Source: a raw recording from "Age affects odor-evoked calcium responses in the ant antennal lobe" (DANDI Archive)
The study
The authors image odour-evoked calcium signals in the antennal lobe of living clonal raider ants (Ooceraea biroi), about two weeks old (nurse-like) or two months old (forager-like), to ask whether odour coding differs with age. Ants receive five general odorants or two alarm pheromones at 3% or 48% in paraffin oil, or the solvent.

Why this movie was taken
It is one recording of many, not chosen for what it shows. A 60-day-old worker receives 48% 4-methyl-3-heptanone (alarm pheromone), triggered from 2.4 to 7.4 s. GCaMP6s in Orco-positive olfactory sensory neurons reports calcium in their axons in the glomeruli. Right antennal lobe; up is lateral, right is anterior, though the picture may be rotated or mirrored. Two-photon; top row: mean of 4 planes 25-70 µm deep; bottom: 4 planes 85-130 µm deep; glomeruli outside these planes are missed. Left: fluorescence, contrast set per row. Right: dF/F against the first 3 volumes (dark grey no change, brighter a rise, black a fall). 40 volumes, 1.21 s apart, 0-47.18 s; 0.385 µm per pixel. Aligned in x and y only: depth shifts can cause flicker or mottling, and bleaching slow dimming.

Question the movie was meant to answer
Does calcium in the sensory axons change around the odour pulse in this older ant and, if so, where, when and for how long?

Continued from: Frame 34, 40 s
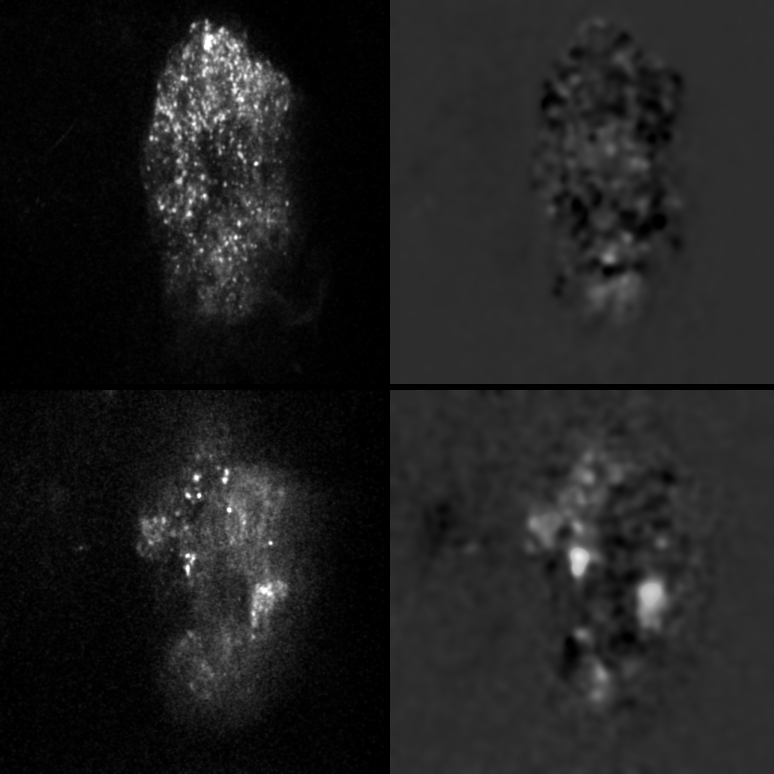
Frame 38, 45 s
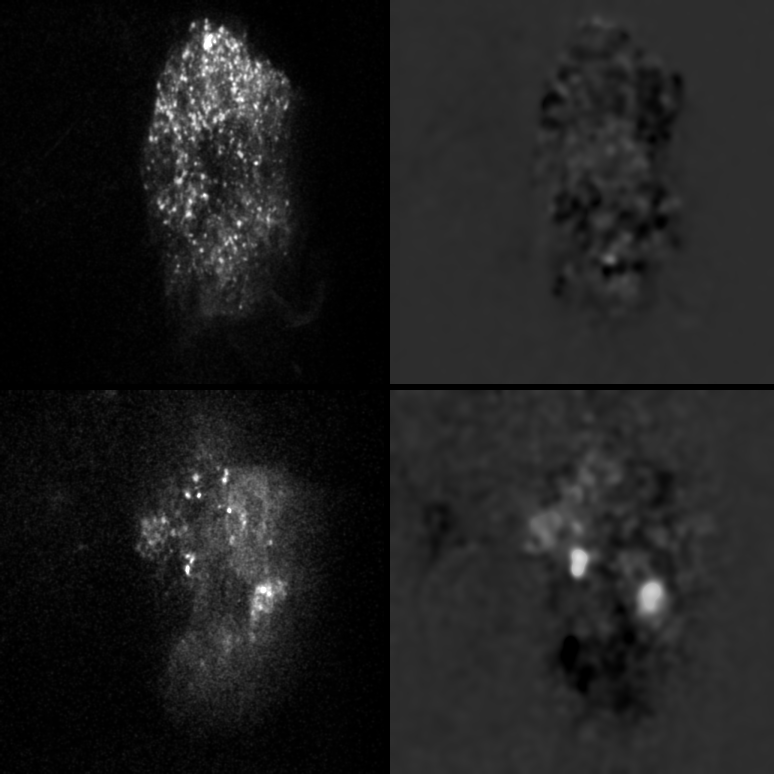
The anterior deep sensory axons are still loaded with calcium more than 37 s after the valve closed. The core of the patch stays at about +75% from 41 to 45 s, a quarter below its level at 10-19 s, so the slow recovery has gone little further since 40 s. The medial tail stays visible through 44 s, then loses more than half its strength in one volume. Neighbouring axons change in that same volume: the posterior-lateral strands fade and a faint patch appears just posterior to the core. A shift in depth therefore explains the tail's loss better than sudden calcium clearance.

The deep medial rise seen at 40 s is gone by 41 s, leaving the neuropil below baseline. Decay of a brief calcium signal would only bring it back to where it started, so movement is again the likelier cause. That neuropil then partly recovers at 44 s and drops again at 45 s.

The posterior glomerulus dims only slightly, and its medial strand has stopped climbing but stays bright, still without timing that ties either to the pheromone.

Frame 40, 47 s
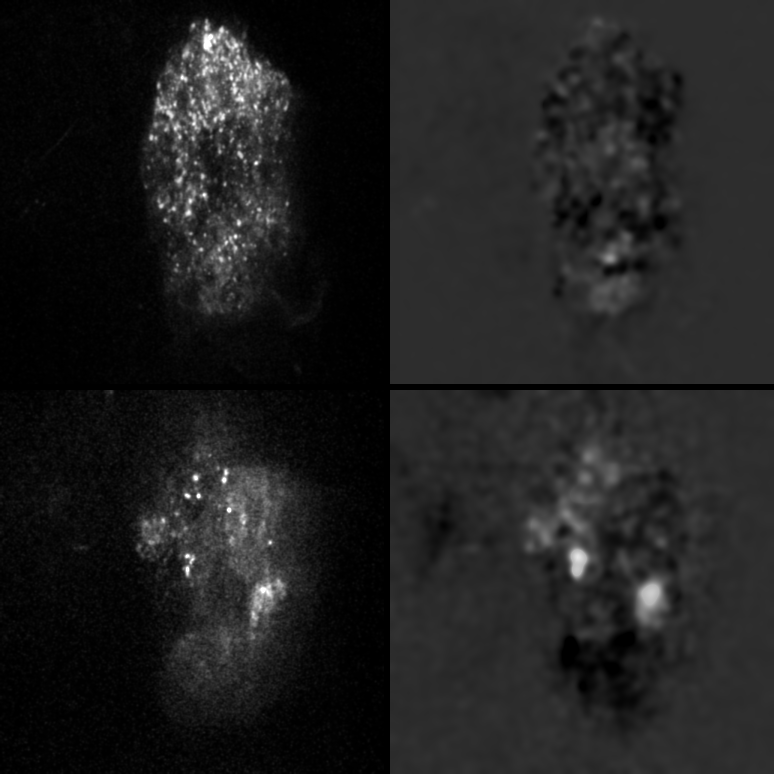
The anterior deep sensory axons are still loaded with calcium as the recording ends, almost 40 s after the valve closed, but they have partly recovered. Their core is at about +70%, roughly 30% below its level at 10-19 s, and its return to rest is not seen. The medial tail returns faintly at 46 s and more clearly at 47 s, which supports a depth shift, not clearance, as the cause of its loss at 45 s.

The rest of the lobe again looks displaced: the deep medial neuropil partly recovers at 46 s, then drops as the superficial medial lobe brightens.

This older ant therefore probably shows one focal pheromone response, faint by 5 s and clear 3-4 s after the trigger, followed by a very slow decline. In another trial of this ant, the same pheromone raised the same site at the same time, whereas isopropanol did not, so the odour link is firmer than persistence alone could make it. The bright strand medial to the posterior glomerulus did not rise with the pheromone in that other trial and is best read as drift. Prolonged firing, lingering odour and slow clearance remain unresolved.

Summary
Olfactory sensory axons carry odour information from the antenna into antennal lobe glomeruli, where they contact projection neurons and local interneurons. GCaMP6s reports calcium only in the Orco-positive axons, so the movie shows input, not lobe output. Before the trigger these axons were at rest, apart from patchy swings best explained by tissue moving in depth. One compact group of terminals at the anterior side of the deep lobe was barely raised at 5 s and clear at 6 s, about 3.6 s after the trigger. Its calcium kept building to about 10 s, past valve closure at 7.4 s, and spread into a medial tail. The core held near +100% until about 27 s, then declined slowly to about +70% at 47 s, a partial recovery. Superficial axons showed mainly shifting mottling. The deep medial neuropil repeatedly fell and rebounded while the anterior core held. A strand medial to the posterior glomerulus brightened from about 16 s, passed the core by 40 s and stayed bright, probably through drift.

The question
Mostly answered. Calcium rises around the pulse at one anterior deep site, perhaps a single glomerulus or two neighbours. The 5 and 6 s frames show the onset, the 7-10 s frames the growth, the 15 and 21 s frames the plateau, and the 34, 40 and 47 s frames the slow decline. Duration is at least 41 s from onset, since the return to rest is not seen. The link to the pheromone is supported by other recordings: in this ant the same pheromone raised the same site again with the same onset, isopropanol did not, and two other older ants also showed one main focal rise deep in the lobe. A solvent trial was not examined, and depth drift may alter the size and decline of the signal. Glomeruli outside the planes could have responded unseen. A single older ant cannot show an effect of age.

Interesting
First, the anterior calcium outlasts the valve by almost 40 s while falling by about a third. Prolonged receptor-neuron firing could keep an alarm signal available, but lingering odour or slow clearance could look similar. Growth just after the valve shuts may only mean that odour reached the antenna late. In flies, calcium in some sensory axons also outlasts the odour by seconds [PMC5960692]. I am fairly sure of the persistence, unsure of its cause. Longer trials, odour-concentration measurements and antennal recordings would separate these.

Second, the medial tail fills after the core, between 7 and 10 s, and does not decline with it. It could be a second, less sensitive glomerulus or uneven filling of one. Confidence is low, because the tail flickers with tissue movement. Faster single-plane imaging, a dose series and a glomerular label would help.

Third, the strand medial to the posterior glomerulus brightens late and lastingly. In another trial of this ant, puncta there were bright before the odour and did not rise with the pheromone, so drift is much likelier than delayed input. A calcium-independent label in the same axons would test this, and would also show whether the medial neuropil's swings are movement.

